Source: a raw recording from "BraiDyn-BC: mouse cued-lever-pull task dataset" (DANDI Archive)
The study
Water-restricted, head-fixed mice learn over 15 sessions to pull a lever with the right forelimb within 1 s of a tone and hold it for water, while the dorsal cortex is imaged. The collection (25 mice) was made to relate cortex-wide activity to movement and learning.

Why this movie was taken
One unselected excerpt, possibly uneventful, from training day 8 (38 of 70 trials rewarded). Awake female VGluT1-Cre::Ai162 mouse VG1-GC#127, 202 days old; GCaMP6s in excitatory neurons reports population calcium through intact skull. Left panel: blue-excited fluorescence. Right: blue minus violet dF/F, brighter = more active, -7.0% to +26.7%, baseline each pixel's 25th percentile in this clip; some blood-flow signal remains on vessels. Olfactory bulbs top, visual cortex bottom, left hemisphere left. 0-59.4 s, 199 frames, about 0.3 s apart (9 raw frames averaged); faster changes are blurred. Scale not recorded. Tones (0.2 s): 3.8 s (missed), 24.4 and 55.3 s (successful pulls); water 25.0 and 55.6 s. Long pulls with licking: about 25-34 s and from 55.5 s. Many shorter pulls and lick contacts occur outside cued trials. Load-sensor movement was logged.

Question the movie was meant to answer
Does cortical activity change around tones, pulls, licking, water or body movement, and if so where and when?

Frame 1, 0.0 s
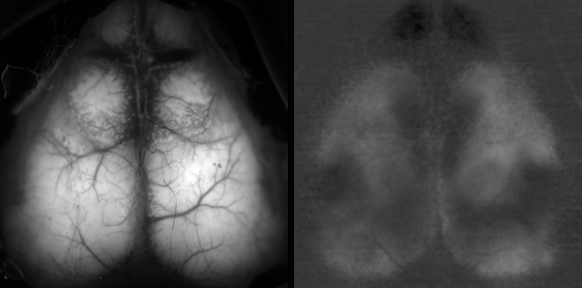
The dorsal cortex of this mouse is a sheet of interconnected areas: motor cortex toward the front, somatosensory cortex behind and lateral to it, retrosplenial cortex along the midline and visual cortex at the back. Excitatory neurons carry GCaMP6s, so each pixel pools calcium from many cell bodies, dendrites and axons, probably weighted toward the upper layers. The indicator decays over hundreds of milliseconds or more, so it smooths spiking. In other work, licking and limb or body movements recruit broad, often bilateral cortical activity, while a right-forelimb pull should also engage the left forelimb sensorimotor areas. The recording tests whether tone, pull, licking and water change this pattern.

No tone has yet sounded, but the cortex is not uniformly quiet. Activity sits modestly above each pixel's low baseline in frontal and lateral sensorimotor cortex on both sides, in a rounded right-hemisphere patch that is probably somatosensory, and in posterior visual cortex, more strongly on the right. Medial frontal cortex and lateral patches of both hemispheres stay near baseline, and the olfactory bulbs fall below it. This patchiness suggests ongoing spontaneous or movement-related activity, though one frame cannot separate them. The thin bright line beside the midline follows a vessel and is probably residual blood-flow signal.

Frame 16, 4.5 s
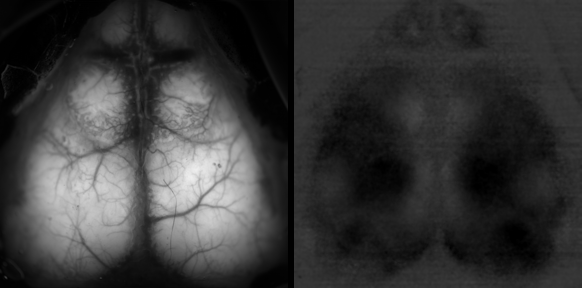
The cortex passes from a deep somatosensory trough into frontal activity during licking and back, with no lasting response to the missed tone at 3.8 s. Retrosplenial cortex brightens on both sides of the midline at 1.5 s while somatosensory cortex sinks to its floor at 2.1 s. Frontal cortex then rises bilaterally from 2.4 s, matching lick contacts logged at 2.3–2.8 s without a lever pull, so orofacial motor drive is a likely source. By 3.0 s right somatosensory and left visual cortex show stronger patches. The frontal rise is nearly gone by 3.6 s, so the decline began before the tone.

At 4.5 s, 0.7 s after tone onset, somatosensory and visual cortex are below baseline in both hemispheres, while medial frontal and midline cortex are relatively spared. The near mirror symmetry suggests shared callosal or thalamic drive, or common arousal input, being withdrawn. GCaMP6s would probably still show a strong tone or pull response, but a weak or brief one could be missed. Bright branching vessels at 2.4 s are best read as residual haemodynamics or brain motion, not spiking; licking is a strong driver of brain motion in other work (PMC12119086).

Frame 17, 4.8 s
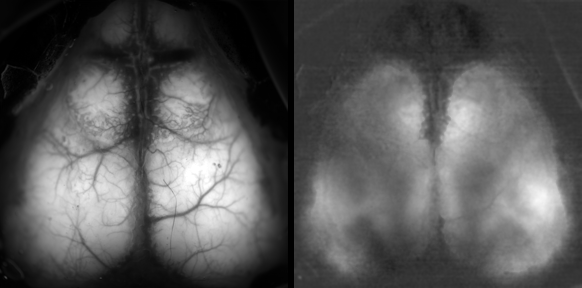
Excitatory populations across both hemispheres are now activated together, within about 0.3 s of the trough and roughly 1 s after the missed tone. The GCaMP6s signal rises most in right posterolateral cortex, in paired medial frontal areas (probably secondary motor cortex) and along retrosplenial cortex. The midline sinus and olfactory bulbs do not join in, which argues against a uniform illumination change. Medial somatosensory cortex, the most depressed area at 4.5 s, recovers but stays weaker than its neighbours, as do parts of visual cortex. The left lateral cortex brightens less than the right.

The breadth and speed suggest common drive, probably thalamic, callosal or neuromodulatory. A lick bout is logged from 5.1 s, just as this frame ends, so preparation for licking or an accompanying facial movement is the likeliest source. The right lateral peak may include auditory or whisker-related cortex, but a direct sensory response to the tone should begin within about 0.1 s. A delayed, tone-triggered behavioural or arousal response remains possible; one trial cannot distinguish this from a self-initiated movement.

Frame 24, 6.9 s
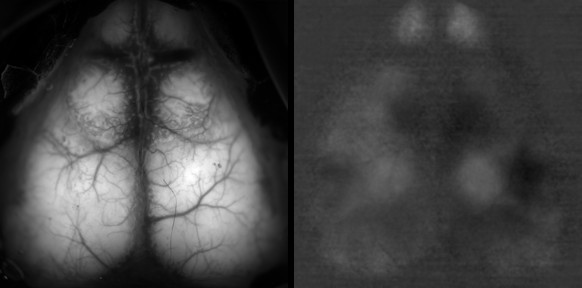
The focal burst is brief, and the cortex passes into a licking and pulling state. The mouse licks from 5.1 s and pulls the lever at 5.2–6.3 s, 1.4 s after the tone and so too late for water. Activity peaks around 5.1 s, when posterior visual cortex brightens on both sides, then the lateral and medial frontal foci fall steeply by 5.4 s. Anterolateral frontal cortex stays active through the pull, more strongly on the left at 5.7–6.0 s, together with paired rounded parietal patches, probably limb or trunk somatosensory cortex. Licking and right-forelimb drive are likely contributors. By 6.0 s the medial frontal and lateral areas that led the rise are among the dimmest. The pattern has mostly faded by 6.9 s, after contact ends, with the right patch clearest.

The dimming of the leading areas suggests inhibition or loss of drive after the burst, but delayed blood-volume increases could also darken them. The midline sinus and its tributaries brighten from 5.1 to 6.3 s, the period of licking, and have settled by 6.6 s. That onset is probably too fast for neurovascular coupling alone, so it favours venous pressure change or brain motion during movement. The olfactory bulbs rise at 6.9 s as cortex quiets, perhaps with sniffing.

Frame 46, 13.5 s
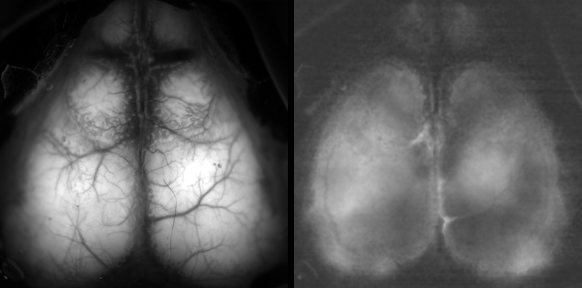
Between tones, the cortex swings between widespread quiet and broad activation, partly in step with the mouse's own licks and pulls. At 7.5–7.8 s compact lateral foci and paired medial frontal foci light up with no logged contact, against quiet parietal and visual cortex, so this pairing does not require licking or pulling; whisking is a possible source. The foci fade into a widespread low by 8.4 s. A short lick and pull at 8.7–9.3 s brings a modest frontal rise. The right lateral patch is again prominent at 10.2 s, and by 11.4 s both hemispheres fall into a deep trough, lowest in somatosensory cortex and shallower along retrosplenial cortex, much as at 4.5 s.

Licking then resumes at 11.8–12.6 s with pulls at 12.1–12.7 and 13.0 s. Frontal and anterolateral cortex have risen bilaterally by 12.3 s, and by 13.5 s activity extends through left lateral sensorimotor cortex, right parietal cortex and posterior visual margins. The load sensor is well above average in this period, so broad bodily feedback is likely; the left dominance fits right-forelimb pulling.

The sinus flares at 9.0 and 12.0–12.6 s, matching the licks, then fades while cortex brightens further, so vascular signal or motion cannot explain the whole rise. The olfactory bulbs are brighter at 6.9 and 10.2 s, between bouts, and dim during them.

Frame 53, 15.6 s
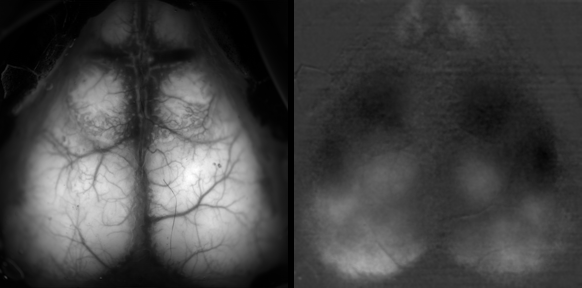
Activity around the last short pulls withdraws from front to back, leaving visual cortex as the most active region. Left sensorimotor and right parietal populations peak around 13.8 s, when a pull is logged at 13.8–14.1 s with no licking. Left lateral cortex is then about twice as active as right, which fits right-forelimb movement, although both parietal patches are equally strong. Frontal cortex weakens by 14.4 s, when the last brief pull is logged, and by 15.0 s its lateral parts are below baseline on both sides, while a medial strip fades more slowly. Left sensorimotor activity shrinks to a rounded parietal patch matching the right one, both probably limb or trunk somatosensory cortex.

Posterior visual activity broadens by 15.0 s and persists at 15.6 s, so GCaMP6s decay alone cannot explain the pattern. Motor drive probably ends while separate visual or arousal-related input continues; the frontal and lateral troughs may also include delayed blood-volume increases.

The olfactory bulbs brighten at 14.1 s with cortex still near its peak, stay bright to 15.0 s, then fade, so they are not simply active when cortex is quiet.

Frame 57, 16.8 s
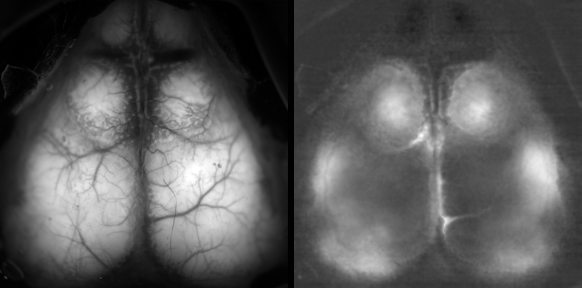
The cortex switches from a frontal and lateral trough to a new bilateral activation as a self-initiated lick bout begins, with no tone sounding. Frontal and lateral populations first sink further, deepest in right lateral cortex at 15.9 s, while the paired parietal patches fade and visual activity persists. Between 16.2 and 16.5 s lateral cortex flips from its darkest state to active, right more strongly, as paired medial frontal foci appear; both intensify by 16.8 s. The first lick contact is logged at 16.7 s and the lever moves at 16.9 s, so the foci begin at or just before contact. Medial parietal somatosensory cortex stays comparatively quiet.

This resembles the 4.8 s burst, which also met the start of a lick bout, so a tone is not needed. In other work, whisking engages barrel and frontal motor areas together; whisking or facial movement as the mouse reaches for the spout is one possibility, as the lateral patch could include barrel or auditory cortex.

The abrupt reversal makes slow blood-volume change an unlikely main cause of the lateral trough. The sinus and its tributaries flare only at 16.8 s, after the neural rise began but together with licking. The olfactory bulbs fall below baseline from 15.9 s, before the burst.

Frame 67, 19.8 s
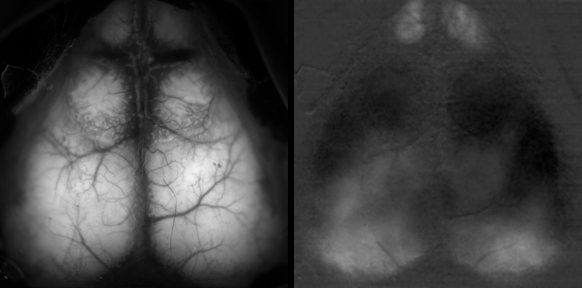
Activation spreads out of its frontal and lateral foci into parietal cortex while the mouse licks (to 18.3 s) and pulls (16.9–17.9 s), then collapses from the front while visual cortex stays active. By 17.4 s the medial frontal and lateral peaks have given way to a flatter bilateral rise, brightest in right posterior visual cortex. Medial parietal populations, quiet at 16.8 s, now join, peak near 17.7 s and by 18.3 s form paired patches, probably limb or trunk somatosensory cortex. This handover resembles 4.8–6.0 s, which suggests a recurring sequence of movement initiation followed by bodily feedback; a late lick-and-pull bout accompanied that one too.

Frontal cortex weakens by 18.9 s, after contact ends, and by 19.8 s frontal and lateral areas are in a trough. Loss of drive and delayed blood-volume increase could both contribute, but sustained visual activity argues against a uniform undershoot. The sinus flare is gone by 18.6 s, as licking stops.

The olfactory bulbs switch on by 18.3 s and stay active as cortex quiets. As at 14.1 s, they rise late in a bout, so their drive may be loosely coupled to it rather than fully separate.

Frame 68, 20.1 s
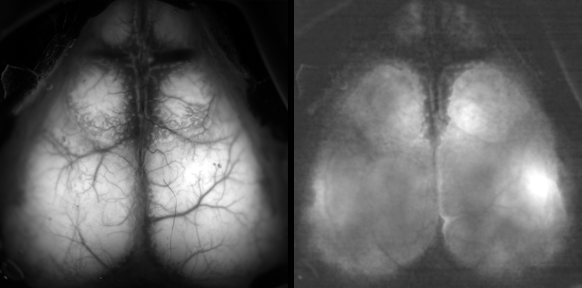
The cortex flips from the frontal and lateral trough into another sharp burst within about 0.3 s, as a short lick bout begins (20.2 s) and again with no tone sounding. GCaMP6s rises across both hemispheres but peaks in a compact right lateral focus and a right medial frontal focus, with weaker partners on the left. The right lateral populations had been among the most depressed at 19.8 s. Medial parietal cortex rises less, and visual cortex, already active, hardly changes, so this is not a uniform brightness shift. No pull has yet been logged, so the burst does not need lever movement.

The pairing repeats 4.8 and 16.8 s, each after a deep trough and each at the start of licking. In other work, barrel and whisker motor cortex activate together during whisking or whisker contact, which is a plausible but unproven source here; right dominance would implicate the left whiskers. Release from a synchronised quiet state is an alternative, and could coincide with movement onset.

The sinus brightens mainly along its right edge, fitting brain motion or venous pressure as licking starts. The olfactory bulbs dim as the burst begins, so they do not share its immediate drive.

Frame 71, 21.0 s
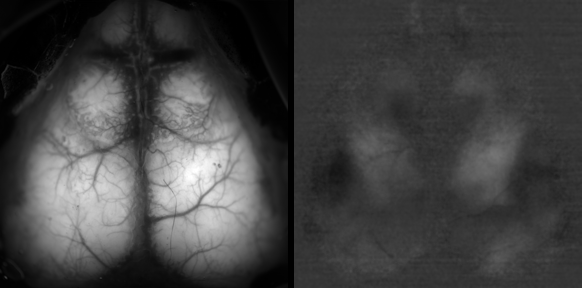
The burst ends almost as fast as it began, and residual activity moves from lateral and medial frontal cortex to parietal cortex as a lick bout of about 0.5 s finishes with one brief lever movement at 20.7 s. By 20.4 s the medial frontal foci have largely faded and the right lateral focus is much weaker. By 21.0 s left lateral cortex and medial frontal cortex are below their surroundings, while paired parietal patches stand out, the right more strongly, with weaker activity in right posterior visual cortex. The patches are themselves falling and stand out because their neighbours fall further.

This resembles the handovers after 4.8 and 16.8 s but is faster and weaker, in keeping with the much shorter bout. Brief whisker or facial drive followed by limb or trunk feedback is one guess; inhibition after the burst may deepen the troughs. The fall is quick for GCaMP6s, so imperfect blood-flow correction may contribute.

The sinus and its tributaries flare at 20.4 s, after neural onset but during licking, and are quiet by 21.0 s, favouring movement or venous pressure. The olfactory bulbs brighten at 20.4 s, then fade, again lagging the cortical onset.

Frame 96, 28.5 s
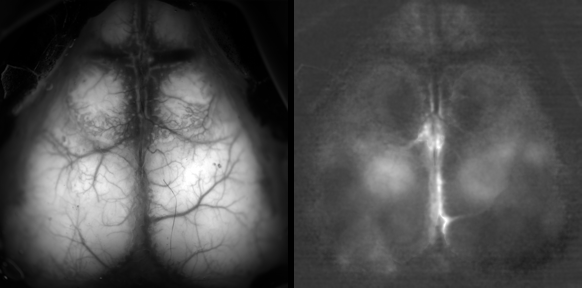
The cortex moves from a fluctuating state before the tone into a sustained, bilateral pattern during the rewarded pull and licking. Lateral populations sink deeply by 22.2 s while visual cortex stays active; licks at 22.3–22.7 s bring a small frontal rise and stronger visual activity. Lateral cortex recovers above baseline by 24.0 s but falls again across the tone. At 24.6 s, just after tone onset, it is low while paired retrosplenial strips stand out, but a tone response is not established.

At 24.9 s, with the first lick and pull, retrosplenial cortex peaks and frontal cortex rises on both sides. Right visual cortex peaks at 25.2 s and anterolateral frontal cortex at 25.5 s, so the frontal rise starts no later than water. In other work anterolateral motor cortex supports licking, a likely contributor. By 26.1 s parietal patches have joined, while medial frontal ovals and posterolateral areas are dim. The frontal rise weakens by 26.7 s, but the patches grow to a peak at 28.2 s, stronger on the left. Right-limb feedback could contribute; body movement is also highest around 26–28 s. Licking, pull and reward overlap, so their drives cannot be separated.

The sinus brightens from 24.9 s, with dips at 27.3 and 28.2 s, probably from brain motion or venous pressure. The olfactory bulbs dip at 25.8 s and rise by 26.7 s.

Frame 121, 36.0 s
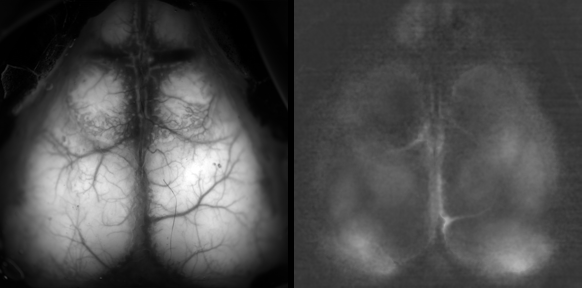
The cortex leaves its pull-and-lick state in stages, passing from parietal to lateral and then visual activity. The parietal patches decline gradually, still stronger on the left, from about 16% at 28.2 s to 9% at 30.9 s, while posterior visual cortex stays low. They are nearly lost by 33.6 s, slightly before the pull and licking end at about 34.4 s. Body movement falls over the same seconds, so bodily feedback probably fades as the mouse settles, or the response adapts.

Anterolateral and right lateral populations rise by 33.6 s and remain active at 34.8 s, while medial cortex is low. Licking has only just stopped, and GCaMP6s decays slowly, so this short outlasting does not exclude a licking source; facial or whisker movement is also possible. Right visual activity rises from 33.9 s, and visual cortex is strong on both sides at 36.0 s, early in a new lick-and-pull bout that also revives the parietal patches.

The olfactory bulbs climb steadily from 29.7 to 34.8 s, then fade, so they do more than rise late in bursts; sustained sniffing or licking-related breathing is plausible. The sinus signal wanes during the long bout despite continued licking, is absent at 34.8 s and returns with licking at 35.7–36.0 s, so it marks bout onset more than continued contact.

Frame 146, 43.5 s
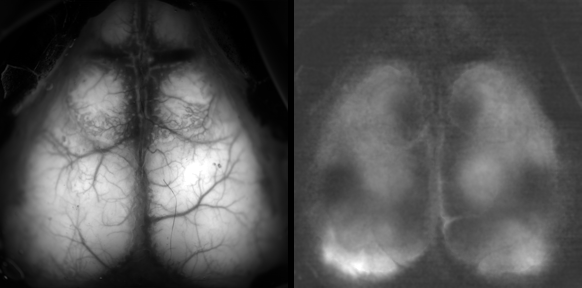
Between trials, the cortex cycles through its earlier patterns around two self-initiated lick-and-pull bouts without a tone. Lateral sensorimotor populations sink on both sides by 38.1 s, and at 38.4 s medial frontal and retrosplenial strips become active beside them with no contact logged. This resembles 24.6 s, so that pattern need not be a tone response. Licking (39.1–40.0 s) and a pull (39.1–39.8 s) then bring lateral, frontal and parietal cortex up together; the parietal patches peak near 40.8 s, after contact ends, and persist at 41.1 s as frontal cortex quiets. By 42.3 s only visual and weak posterolateral activity remains.

A second bout, with licking at 42.5–43.5 s and a pull at 42.7–43.2 s, raises anterolateral frontal cortex and the parietal patches bilaterally by 43.5 s, with medial frontal ovals and posterolateral patches low. This resembles the rewarded state at 26.1 s, so that state requires neither tone nor water; licking and pulling suffice as a likely source. Visual cortex stays active throughout and is strongest on the left at 43.5 s, so movement does not always go with low visual activity. Arousal could sustain it, though movement may exaggerate its jagged posterior edge.

The sinus flares at 39.3 and 42.6 s, as each bout starts. The olfactory bulbs are active at 37.2 and 41.1 s, between bouts, but dim at 42.3 s.

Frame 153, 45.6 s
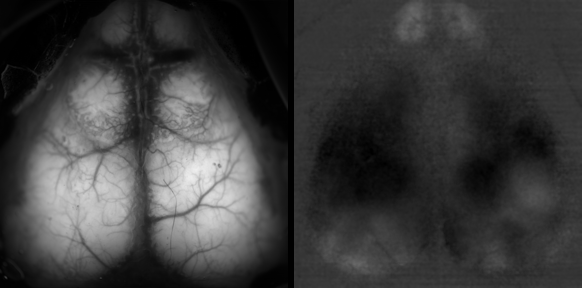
The active state shuts down region by region once the bout ends (pull to 43.2 s, licking to 43.5 s), finishing in a trough deepest where somatosensory activity had just been strongest. The right parietal patch brightens by 43.8 s, while frontal activity fades from 44.1 s, leaving paired parietal patches and visual cortex active at 44.4 s. The patches are gone by 45.0 s and among the darkest areas at 45.6 s, with midline cortex spared. Loss of limb or trunk feedback plus inhibition is likely; delayed blood-volume increases may deepen the dip.

Right posterolateral populations, quiet at 43.5 s, rise instead without any logged contact, forming a compact focus at 45.3 s that is weakening at 45.6 s. Left-whisker or auditory drive is possible. Medial frontal cortex brightens only faintly on the right, so this lateral focus can occur without the full bilateral burst. Visual activity now collapses too, so it does not always outlast frontal and parietal activity.

The olfactory bulbs switch on by 43.8 s and stay active through the trough. The sinus signal has nearly vanished by 43.8 s, as licking stops, while cortex is still bright, so the two are dissociable.

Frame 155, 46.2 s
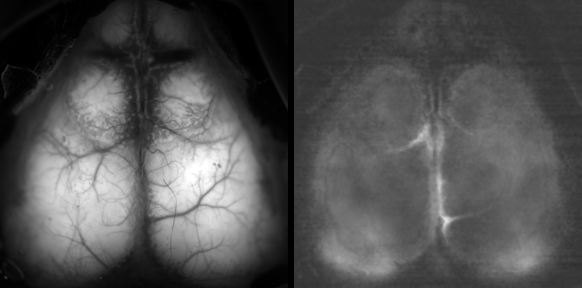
The cortex leaves its trough within about 0.6 s as a self-initiated bout begins (licks from 45.8 s, pull from 45.9 s), in a broad bilateral rise led from the back rather than by the medial frontal and lateral foci of the earlier bursts. Left visual cortex strengthens first, at 45.9 s, while somatosensory populations are only partly recovered. By 46.2 s visual cortex is strongest on both sides, and frontal, lateral and parietal cortex have risen to a similar, diffuse level. The right posterolateral focus merges into this rise, so it did not seed a focal burst. A lick-and-pull bout can therefore begin without the focal burst.

Movement-related drive combined with diffuse arousal input is a plausible cause. The sinus and its tributaries flare at 45.9 s, with the first licks, before most of the cortical rise; at 16.8 and 20.4 s they also flared with licking, but the neural burst came slightly earlier. The vascular signal is thus tied to licking, while cortical timing varies. So fast a vascular change fits brain motion or venous pressure, which may add to the flat cortical signal and its edges. The olfactory bulbs dim as cortex rises, arguing against a uniform illumination change.

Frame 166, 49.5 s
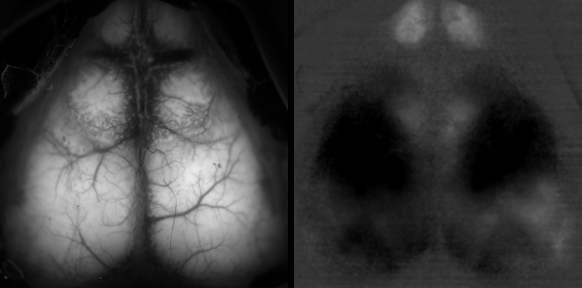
The rise develops into strong sensorimotor activation while the mouse licks and pulls, then reverses into a deep trough within about 2 s of the bout ending. By 46.8 s GCaMP6s is high in anterolateral frontal and parietal cortex on both sides, with a compact right lateral focus, while medial frontal ovals lag. The parietal patches peak near 47.1 s and still stand out at 47.4 s. This resembles 26.1 and 43.5 s, and licking to 47.2 s with pulls at 45.9–46.7 and 47.2 s makes orofacial and limb drive the likely source.

Most activity collapses by 48.0 s, with visual cortex outlasting it. Medial frontal and retrosplenial populations then truly brighten at 48.9 s as sensorimotor cortex sinks, repeating the opposition at 24.6 and 38.4 s. No contact is logged then, so this opposition belongs to the quiet interval. In other work these midline areas form a default-mode-like network, one plausible explanation. By 49.5 s the midline weakens and the trough deepens across the recently active territory; lost drive, inhibition and delayed blood-volume increase could combine. Right posterolateral activity persists.

The sinus flare fades by 47.4 s, as licking stops, while cortex stays bright. The olfactory bulbs switch on then and are bright again in the trough.

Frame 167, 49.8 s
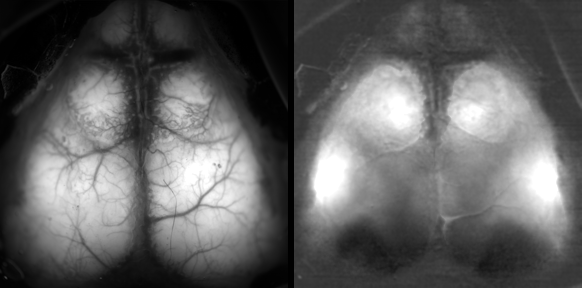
The cortex flips from its deepest sensorimotor trough into the strongest focal burst within about 0.3 s, again with no tone, as licking (49.8 s) and a pull (49.9 s) begin. GCaMP6s peaks in compact lateral foci and paired medial frontal foci, as at 4.8, 16.8 and 20.1 s, and frontal cortex rises around them. All four bursts therefore fall within about 0.3 s of the start of a lick bout. Medial parietal populations recover only to an intermediate level, while visual cortex stays low on both sides, so visual activation is not needed for this burst.

Both hemispheres now respond strongly, so the earlier right bias is not fixed, although the lateral peaks reach the top of the display range and any remaining difference is hidden. This fits bilateral whisking or facial movement accompanying the lick onset and engaging barrel and whisker motor cortex better than left-whisker contact alone, though no whiskers are seen. Release from a synchronised quiet state also remains possible, as each such burst follows a trough.

Reversal this fast must be mainly neural rather than blood volume. The sinus and one right-hemisphere tributary brighten only thinly so far. The olfactory bulbs fall sharply as cortex rises, repeating their dissociation at burst onset.

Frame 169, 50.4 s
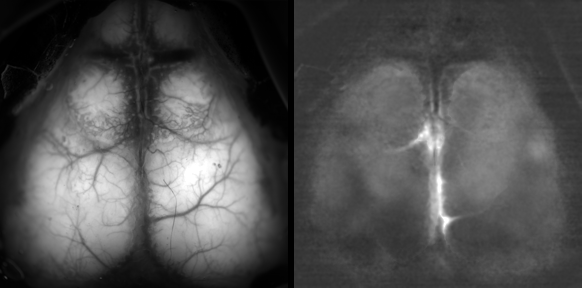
The focal burst collapses within about 0.6 s, leaving a broad, moderate activation while licking and the pull continue. The lateral and medial frontal populations lose at least a third of their signal by 50.1 s and most of it by 50.4 s, on both sides together. At 50.4 s only a weak right lateral remnant of the foci is left, the medial frontal ovals are slightly dimmer than the frontal cortex around them, and frontal cortex still stands above baseline. The shared decline suggests a brief common drive that marks the start of the bout, perhaps whisking or facial movement, rather than its continuation. It is fast for GCaMP6s, so imperfect blood-flow correction may contribute.

Parietal populations hold the level they reached at 49.8 s while the foci fall around them, so they become relatively prominent without a new rise. Visual cortex recovers from its low to about baseline by 50.4 s as the foci fade, so its suppression was brief.

The sinus and tributaries on both sides flare at 50.1 s, after neural onset as at 16.8 and 20.4 s, and persist as licking continues, fitting venous pressure or brain motion. The olfactory bulbs dim further by 50.4 s.

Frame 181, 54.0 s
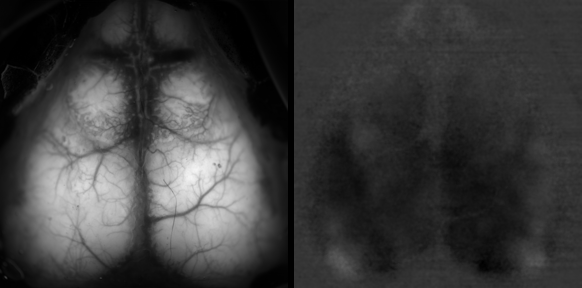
The burst hands over to a sensorimotor pattern that lasts as long as the lick-and-pull bout. By 51.0 s anterolateral frontal cortex and the parietal patches are active on both sides, while the medial frontal ovals and lateral areas at or beside the burst foci sink. Licking and limb movement, logged until 51.4 s, are the likely drive, with post-burst inhibition in the foci. After contact ends, activity contracts along the sensorimotor band to paired round parietal patches at 52.2 s, probably limb or trunk somatosensory cortex, which are gone by 52.8 s.

Visual populations then drop sharply, most deeply on the right, while a right lateral focus persists. Medial frontal and retrosplenial cortex rise briefly from 53.1 s, just before isolated licks at 53.3–53.5 s, and are partly overlain by a sinus flare at 53.4 s. This time anterolateral frontal cortex barely responds, so a few licks need not recruit it strongly. At 54.0 s most cortex is in a trough, except small bilateral posterolateral foci, perhaps lateral visual areas.

The olfactory bulbs peak near 51.3 s, at the end of licking while frontal cortex is still active, again lagging the burst by about 1.5 s.

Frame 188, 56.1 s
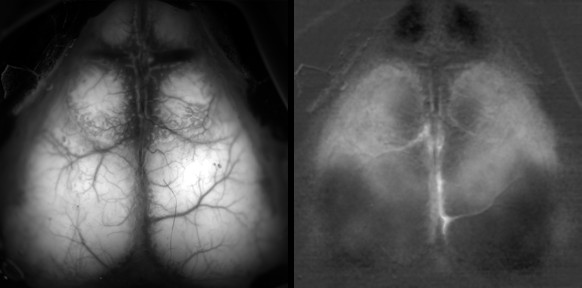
A strong visual-cortex burst comes and goes before the tone, then cortex enters its pull-and-lick pattern. Posterolateral foci spread at 54.3 s and fill visual cortex on both sides at 54.6 s, more strongly on the right, with weaker medial frontal and retrosplenial activity. No contact is logged; a visual input, eye movement or arousal could drive it, and none is established. By 55.2 s most of it has gone, leaving lateral and parietal somatosensory cortex in a deep trough and the midline spared.

The parietal part of this trough is present before the tone at 55.3 s, so a similar state at 24.6 s was probably not tone-evoked. Licking starts at 55.3 s, within 0.1 s of the tone, and the pull at 55.5 s, when frontal cortex recovers faintly. Anterolateral frontal cortex then activates bilaterally by 55.8 s and parietal cortex by 56.1 s, while medial frontal ovals and visual areas stay low. This matches 26.1 s, fitting licking and limb feedback, although parietal activity shows no left bias yet. Tone, pull and water are too close to separate, and the first lick may be self-initiated rather than prompted by the tone.

The sinus flares from 55.5 s, probably with movement, and the olfactory bulbs fall sharply by 56.1 s.

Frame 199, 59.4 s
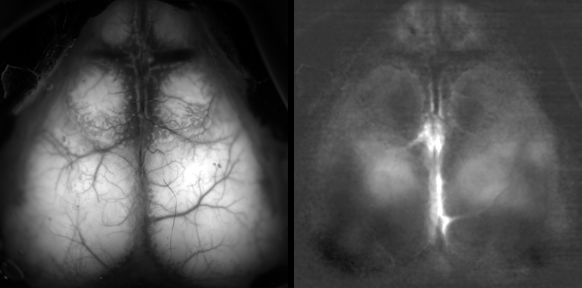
The cortex settles from a broad frontal activation into a sustained somatosensory state while the long pull and licking continue. Anterolateral frontal activity is falling on both sides by 56.7 s and is largely gone by 57.6 s, leaving paired parietal patches that persist to 59.4 s. The same order followed the 24.4 s tone, so frontal populations are probably recruited most strongly at movement or licking onset and less while it is maintained; my licking explanation needs that limit.

The left patch becomes brighter than the right by 58.2 s, supplying the bias missing at 56.1 s and fitting right-limb feedback. The right patch and a small lateral spot also stay active, so posture, face or trunk may contribute. Such patches also appear uncued, but here they last longer, suggesting continuing drive.

Visual cortex stays low, especially posteriorly, as in the first rewarded pull, although 43.5 s shows that this is not obligatory. The olfactory bulbs recover and rise above baseline by 59.4 s, again late. The sinus dips at 58.2 s, then flares, without matching the patches.

